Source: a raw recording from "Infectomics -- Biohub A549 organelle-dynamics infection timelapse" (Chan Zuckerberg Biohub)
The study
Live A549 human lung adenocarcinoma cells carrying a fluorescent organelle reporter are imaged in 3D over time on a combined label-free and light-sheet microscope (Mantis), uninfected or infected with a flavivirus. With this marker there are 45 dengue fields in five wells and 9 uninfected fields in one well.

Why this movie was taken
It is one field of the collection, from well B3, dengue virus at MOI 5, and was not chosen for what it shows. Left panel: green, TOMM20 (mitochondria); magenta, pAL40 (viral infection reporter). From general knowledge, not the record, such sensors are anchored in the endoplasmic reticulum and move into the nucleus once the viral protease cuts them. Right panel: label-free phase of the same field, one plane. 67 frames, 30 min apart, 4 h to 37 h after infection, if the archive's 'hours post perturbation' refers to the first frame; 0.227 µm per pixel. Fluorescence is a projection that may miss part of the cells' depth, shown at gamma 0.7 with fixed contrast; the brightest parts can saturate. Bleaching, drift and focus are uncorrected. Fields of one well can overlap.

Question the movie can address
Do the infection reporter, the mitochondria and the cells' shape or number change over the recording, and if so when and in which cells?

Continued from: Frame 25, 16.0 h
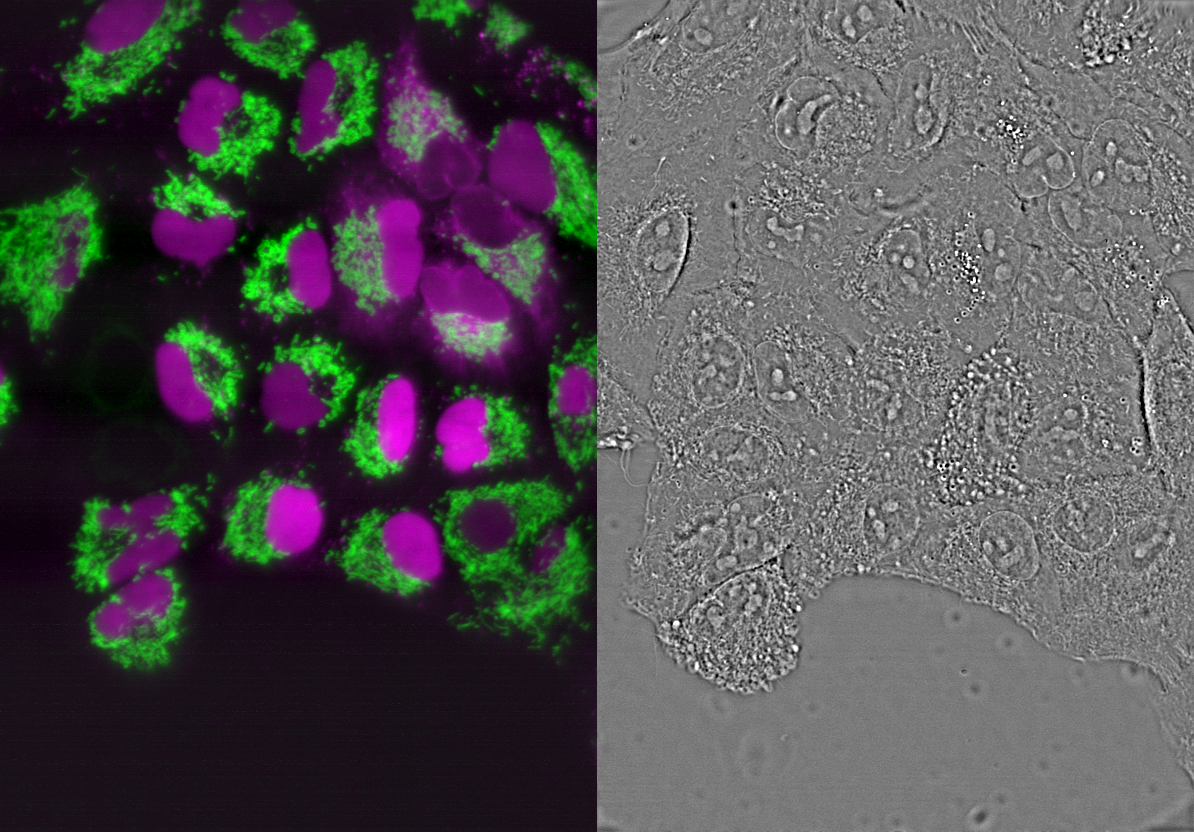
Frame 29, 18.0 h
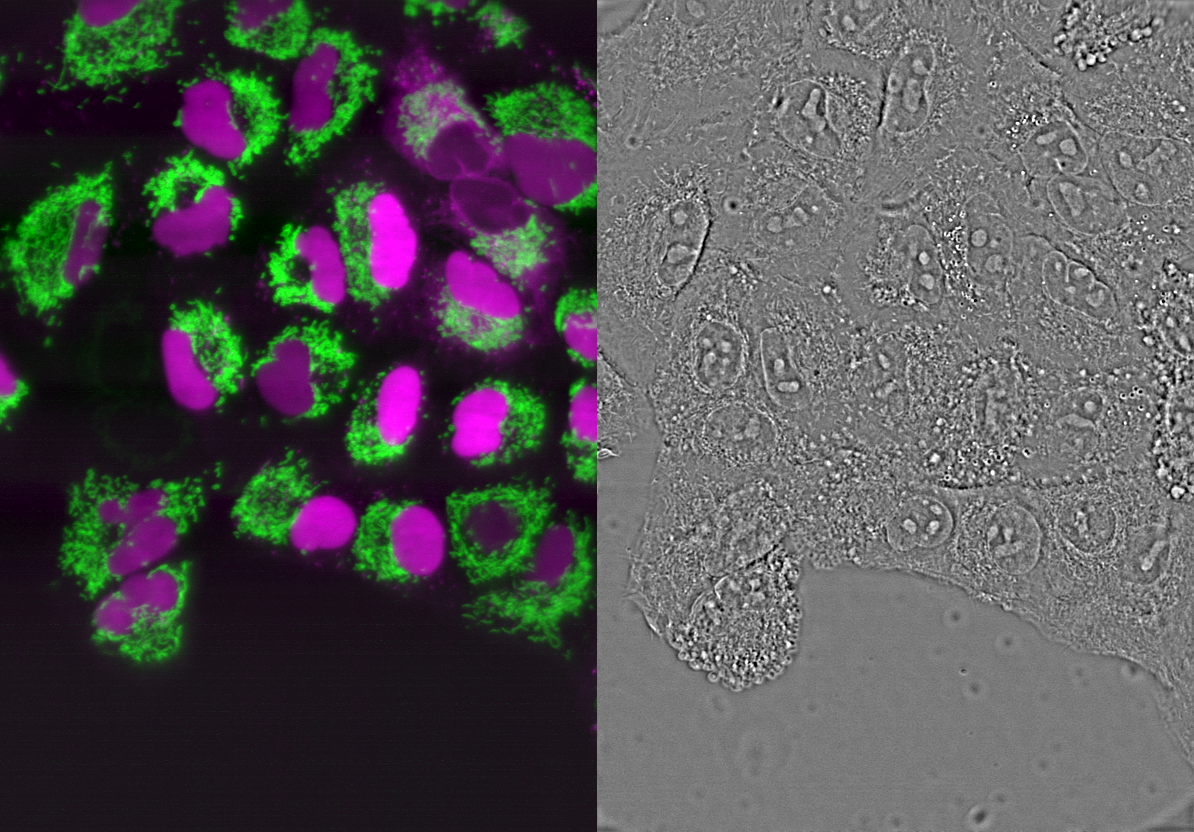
Protease activity now becomes unmistakable in two of the strong expressers. In the leftmost, nuclear reporter climbs almost every half hour to near the display limit, while the reporter haze among its mitochondria fades until TOMM20 dominates there. The lower cell follows, losing its rimmed nucleus and cytoplasmic puncta. Loss from one compartment as the other gains is what cleavage of an ER-anchored pool should produce. Their two neighbours still show dim, rimmed nuclei, so onset differs even among high expressers, probably through differences in infection timing or viral load.

The right-margin cell, already nuclear-positive, was indeed rounding: it shows a metaphase-like plate at 16.5 h, with reporter and mitochondria dispersed, and is two blebbed daughters by 17.5 h. Both nuclei quickly reconcentrate reporter, again consistent with re-import.

Mitochondria remain threadlike around the newly positive nuclei, so cleavage brings no immediate network collapse. The granular cell at the arm's tip stays compact with a blebbed edge, possibly stressed, but I see no clear death.

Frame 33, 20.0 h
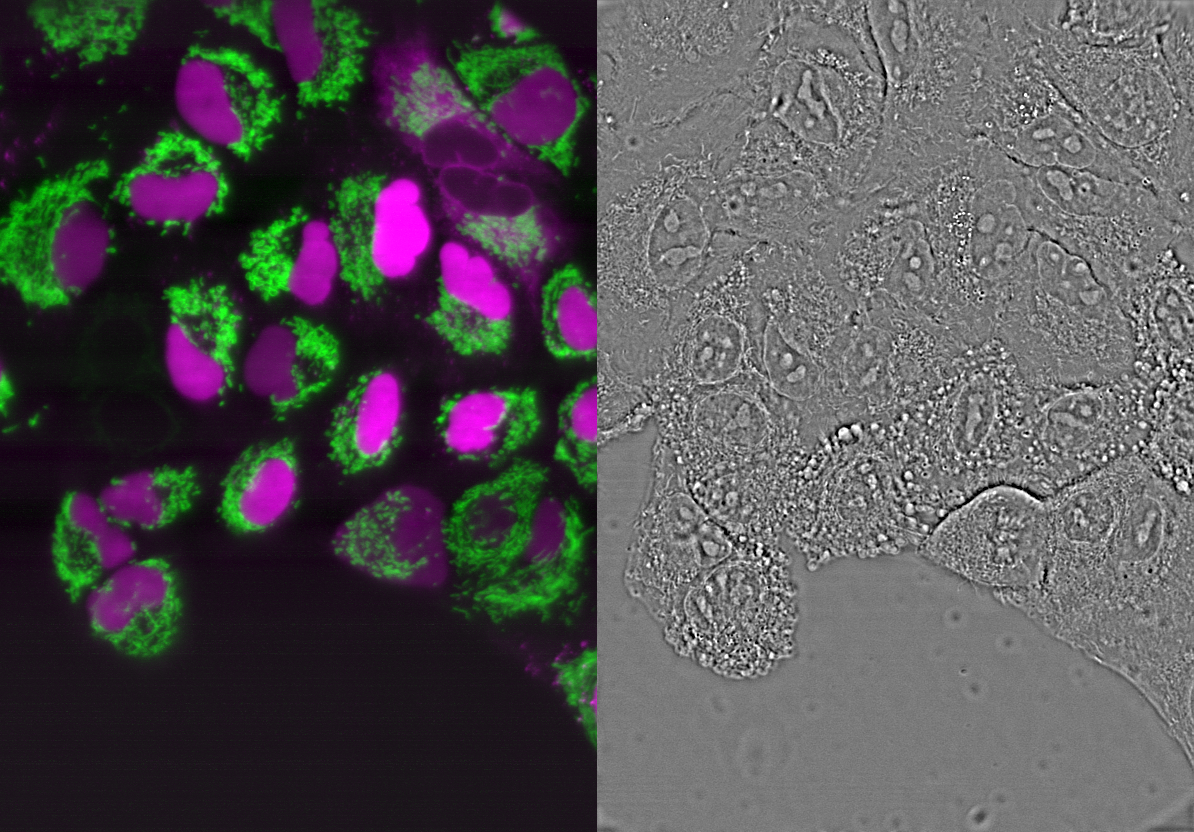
Infected-looking cells keep dividing, while some non-dividing ones begin to change shape. The cell beside the arm's tip, with moderate nuclear reporter, rounds up by 18.5 h with its mitochondria broken into short scattered pieces, splits into two blebbing daughters by 19.0 h, and both have nuclear reporter again by 19.5 h. The notch cell's edge neighbour then enters mitosis: at 20.0 h it thickens, chromosome-like condensation appears, and reporter leaks from its nucleus into the cytoplasm, so the envelope has probably just broken down.

The notch cell itself contracts, its smooth edge turning ragged and vesicle-studded and its one-sided mitochondrial cap wrapping around the nucleus. The central daughters look similarly granular. This could be infection stress or weakened adhesion, but neighbours rounding beside it might also contribute.

The two cleaved strong expressers stay near the display limit with increasingly lobed nuclei, and their two neighbours still hold uncut, rim-localised sensor. I see no death.

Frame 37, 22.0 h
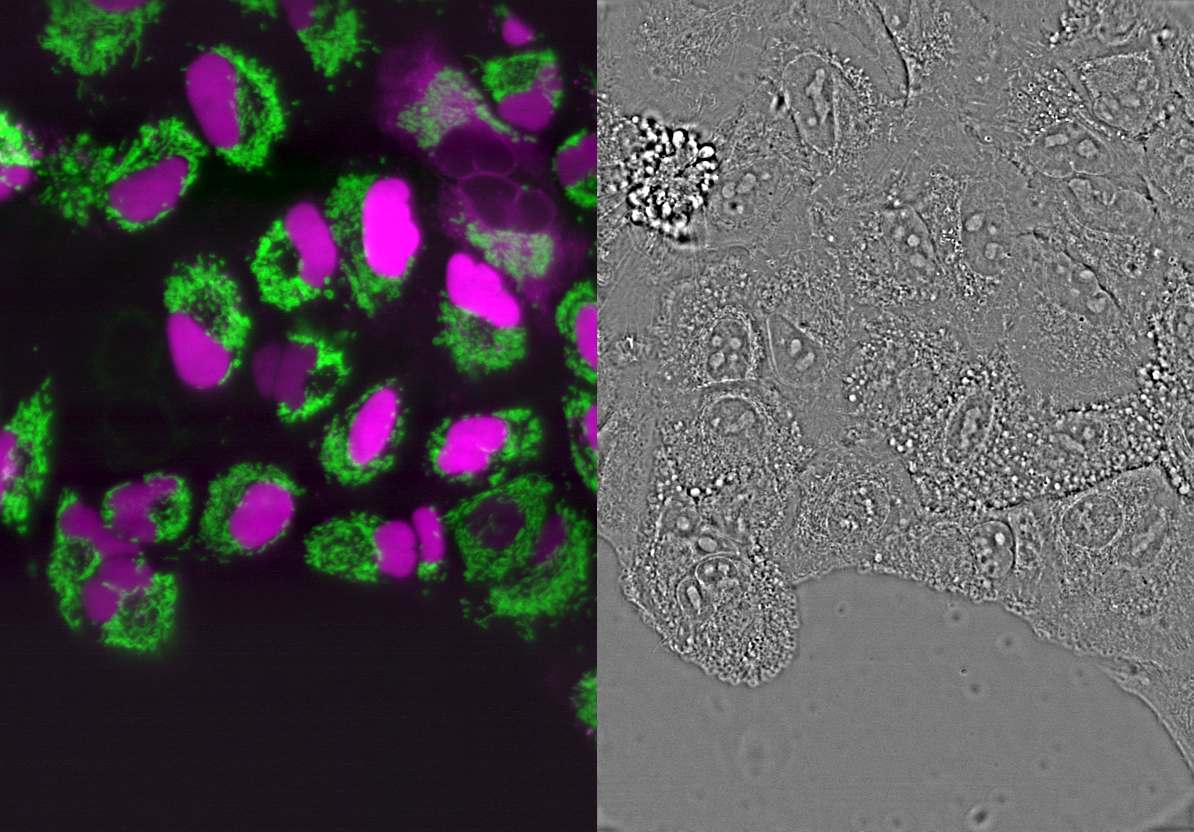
The notch cell's edge neighbour completes division, with two rounded halves at 20.5 h and reporter concentrated in both nuclei by 21.0 h. Most visible mitochondria go to one daughter. They already lay on that side at 20.0 h, so the unequal sharing probably reflects organelle position, although the second daughter's TOMM20 could be hidden or out of depth. A nuclear-positive cell at the upper right also divides by 21.0 h and refills its nuclei by 21.5 h.

The notch cell then flattens and loses its ragged, vesicle-studded look, so its contraction at 20.0 h was probably at least partly mechanical rather than lasting viral damage. The central daughters stay granular.

The first probable death occurs at the left margin. A large nuclear-positive cell, still spread with an even nucleus at 21.5 h, is gone at 22.0 h; where its mitochondria lay stands a refractile, heavily blebbed mass over blurred, clumped mitochondria, with no nuclear or diffuse reporter. Mitosis would spread the reporter through the cell rather than remove it, so collapse with leakage fits better, though displacement out of the field is not excluded. A separate granular cell with its own reporter-filled nucleus enters beside it.

Clear juxtanuclear zones persist in several positive cells, ringed by mitochondria. Two strong expressers remain uncut.

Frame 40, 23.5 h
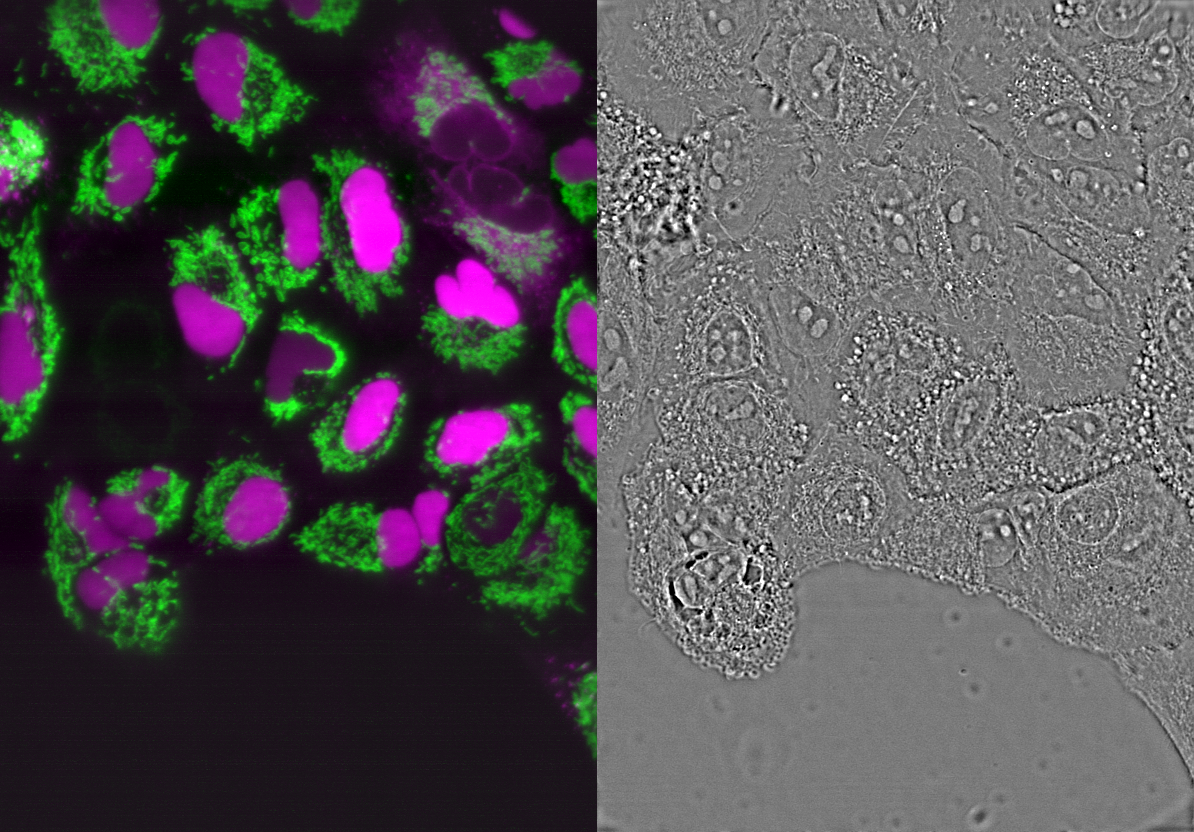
Infected-looking cells now remodel internally rather than divide. The lower cleaved strong expresser's nucleus folds into deep lobes by 23.0 h. A dimmer nuclear-positive cell's nucleus also curves around a clear juxtanuclear zone, while its mitochondria tighten from loose threads into a compact crescent. An expanding Golgi or virus-remodelled ER compartment could push both aside, but altered cytoskeletal tension would look similar. Most other positive cells keep spread mitochondrial networks, so this is not a general collapse.

The blebbed mass at the left margin loses its separate blebs by 22.5 h, leaving a spiky body, and its blurred mitochondria fade and vanish by 23.0 h. The large cell that stood there has not reappeared, which supports its death. Two neighbours are intact: the nuclear-positive cell beside it keeps an even nucleus and threadlike mitochondria, and the granular cell at the margin keeps its nuclear reporter and dense mitochondria, so the granular material now seen there is at least partly a living cell.

At the arm's tip, sharp refractile contours form around the crowded nuclei by 23.5 h, probably from thickening, overlap or vacuoles, yet the mitochondria and nuclear reporter persist. The two uncut expressers still keep rimmed, dim nuclei.

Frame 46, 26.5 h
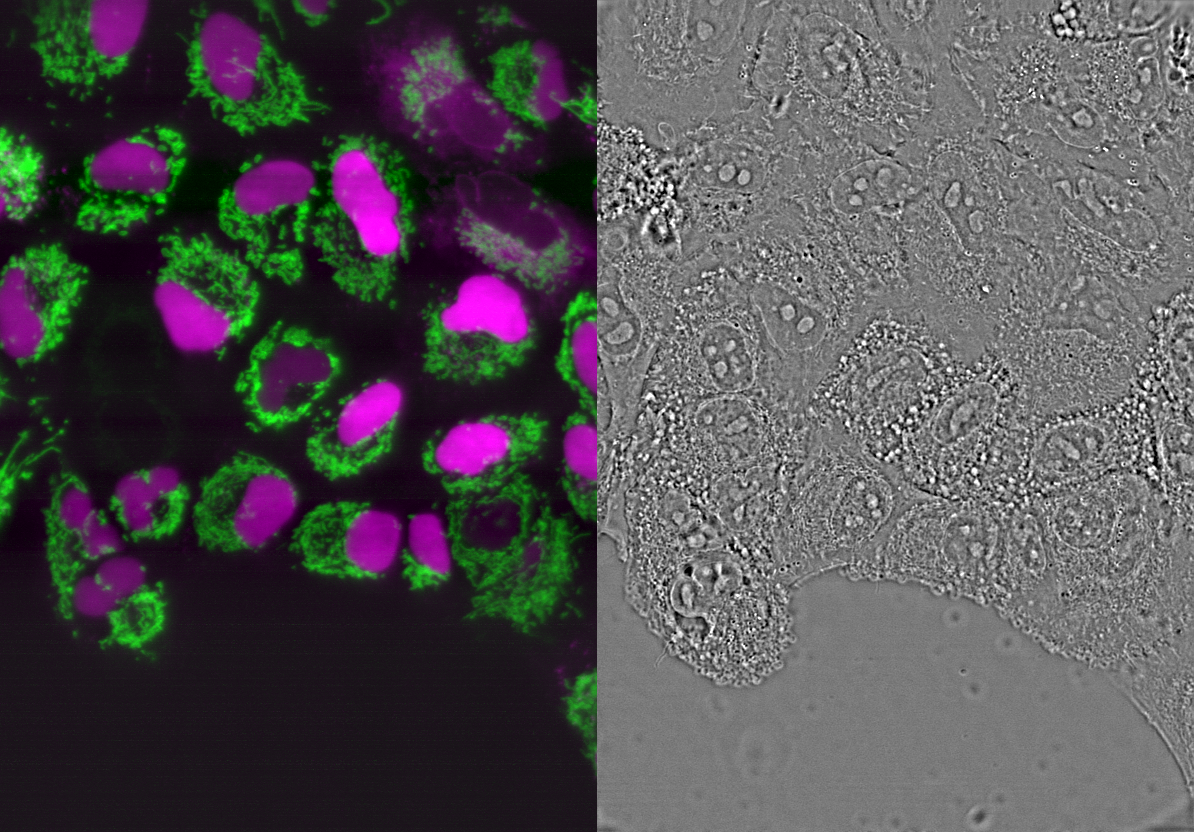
Nuclear remodelling in infected-looking cells proves dynamic, and some of it reverses. The dim nuclear-positive cell's curved nucleus broadens, and its tight mitochondrial crescent loosens into a nearly complete ring by 26.5 h. The lower cleaved expresser's deep lobes also partly smooth out. A steadily enlarging viral compartment, which I raised at 23.5 h, therefore fits less well than changing cytoskeletal forces. Beside the brightest cell, a nucleus swings sideways as a mitochondria-ringed clear zone opens beneath it by 25.0 to 26.0 h, then becomes less distinct, probably through movement of the centrosome-Golgi region.

The edge neighbour's mitochondria-poor daughter now shows a small cluster below its nucleus, so it did inherit some, previously hidden or out of depth, unless the network has since grown.

At the arm's tip, one mitochondrial network contracts into a compact clump and the refractile contours become rounded, vacuole-like bodies, suggesting local stress. Nuclear reporter persists there, and I see no division or clear death. The two uncut expressers separate, their nuclei still dim.

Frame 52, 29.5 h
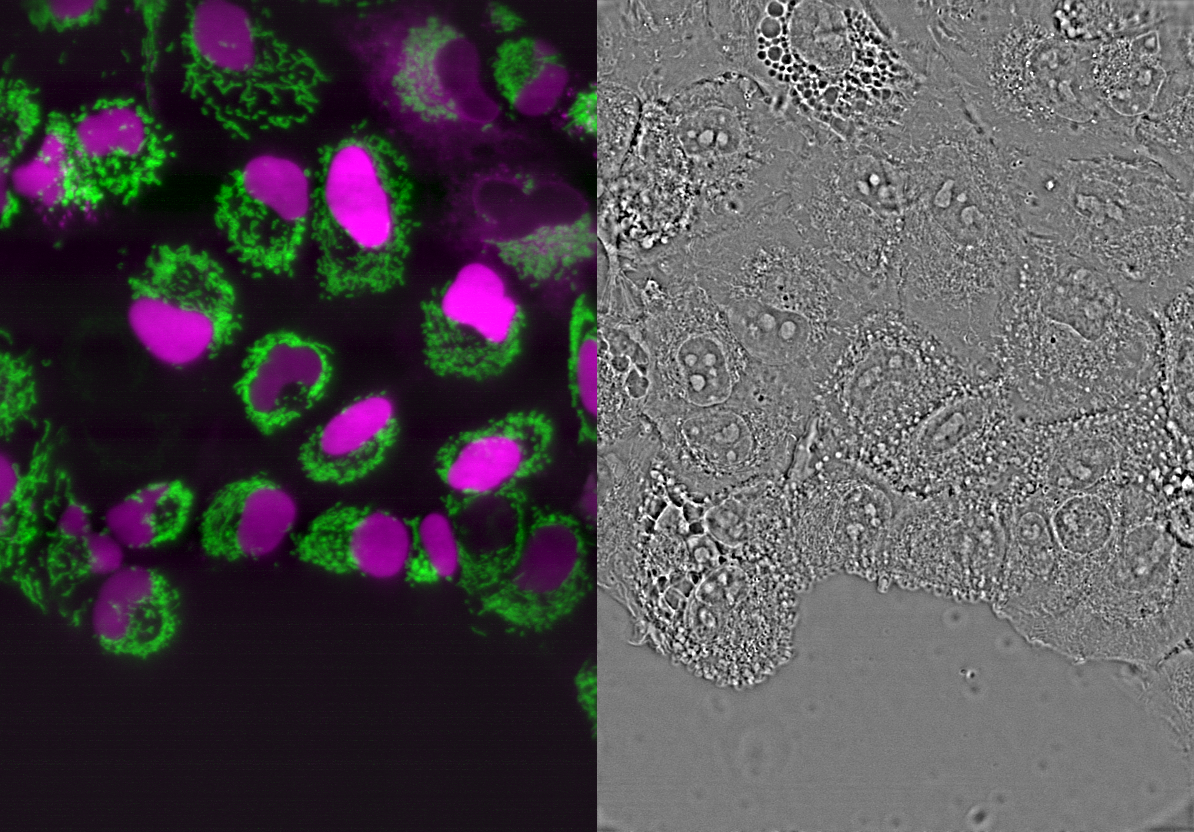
Cytoplasmic vacuolation now becomes a clear stress response in infected-looking cells. The uppermost nuclear-positive cell looks ordinary until about 28.0 h, turns foamy by 28.5 h, and by 29.5 h has large, tightly packed vacuoles around an intact nucleus. Its mitochondria bend into loops at 29.0 h, probably squeezed between the vacuoles, yet persist as threads. The arm and left-margin cells vacuolate too; the arm cell's nuclear reporter sits in small, separate lobes. Swollen ER, as in the paraptosis-like vacuolation reported with Zika virus [PMC6971992], or swollen endosomes could explain this; neither is labelled, and I see no lysis.

The arm-tip clump of mitochondria loosens into a network, so that contraction was reversible. More of the living granular cell at the left margin enters view, with nuclear reporter and abundant mitochondria; it is not the cell lost there at 22.0 h.

One lower edge cell's nucleus comes into clear view by 28.0 h, mainly because it moves out from under its neighbour's mitochondria, since the reporter inside it was already well above its cytoplasm earlier and does not rise now. Of the two uncut expressers, the lower still has a rimmed, dim nucleus; the upper's fills slightly and stays rimmed.

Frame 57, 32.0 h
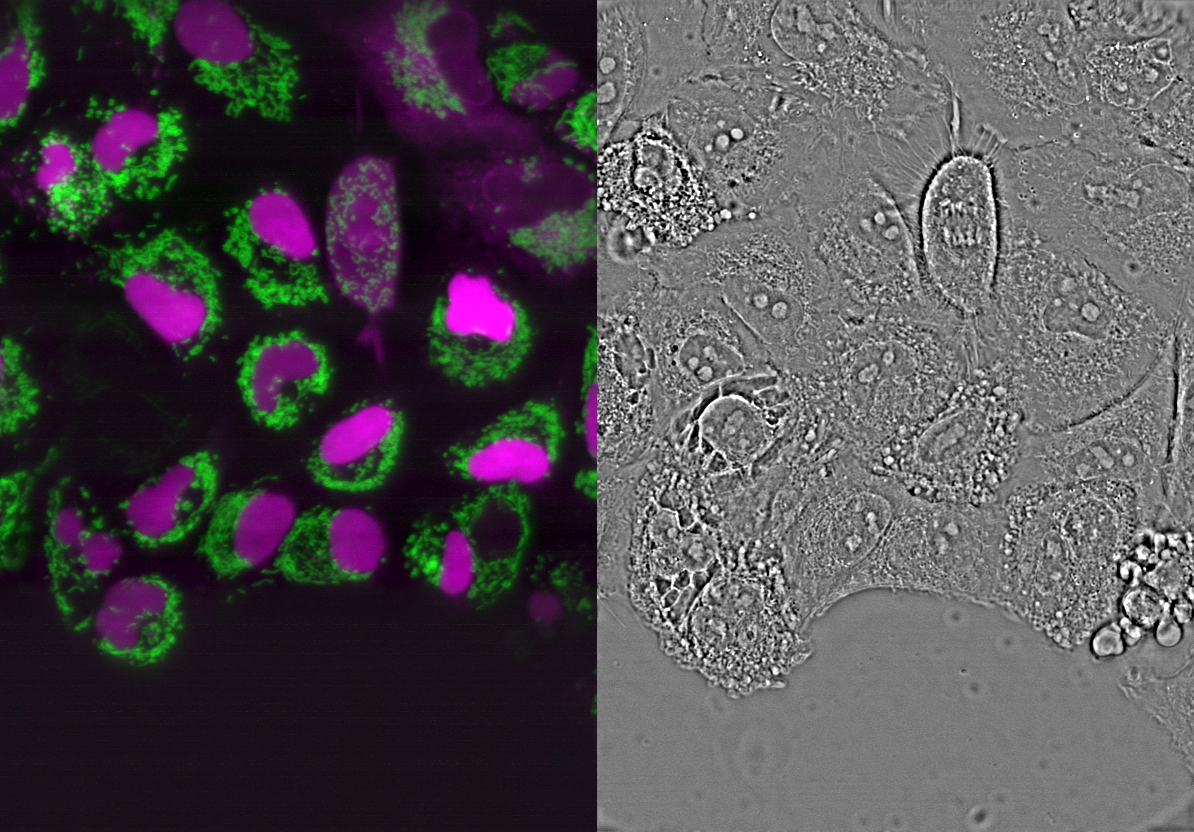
The brightest nuclear-positive cell, a strong expresser that cleaved its sensor by 18 h, enters mitosis. It is still flat at 31.0 h; by 31.5 h its reporter spills into the cytoplasm and its mitochondria scatter as short pieces, probably after envelope breakdown. By 32.0 h it stands on retraction fibres with two parallel chromosome-like bands, probably early anaphase. Heavy sensor cleavage therefore does not block mitotic entry.

Vacuolation looks less terminal than I suggested at 29.5 h: the uppermost cell loses its large vacuoles between 31.0 and 32.0 h. A cell with almost no TOMM20 or reporter signal develops them from 30.0 h; its infection status is unreadable, so it does not show that uninfected cells do this.

The clearest death candidate so far is the nuclear-positive cell at the free edge's right end. Still spread at 31.5 h, it is replaced by a mass of large blebs, with faint mitochondria and a small, dim reporter body, fitting apoptosis; blebbing during division is less likely but not excluded. The lower uncut expresser keeps its rimmed, dim nucleus.

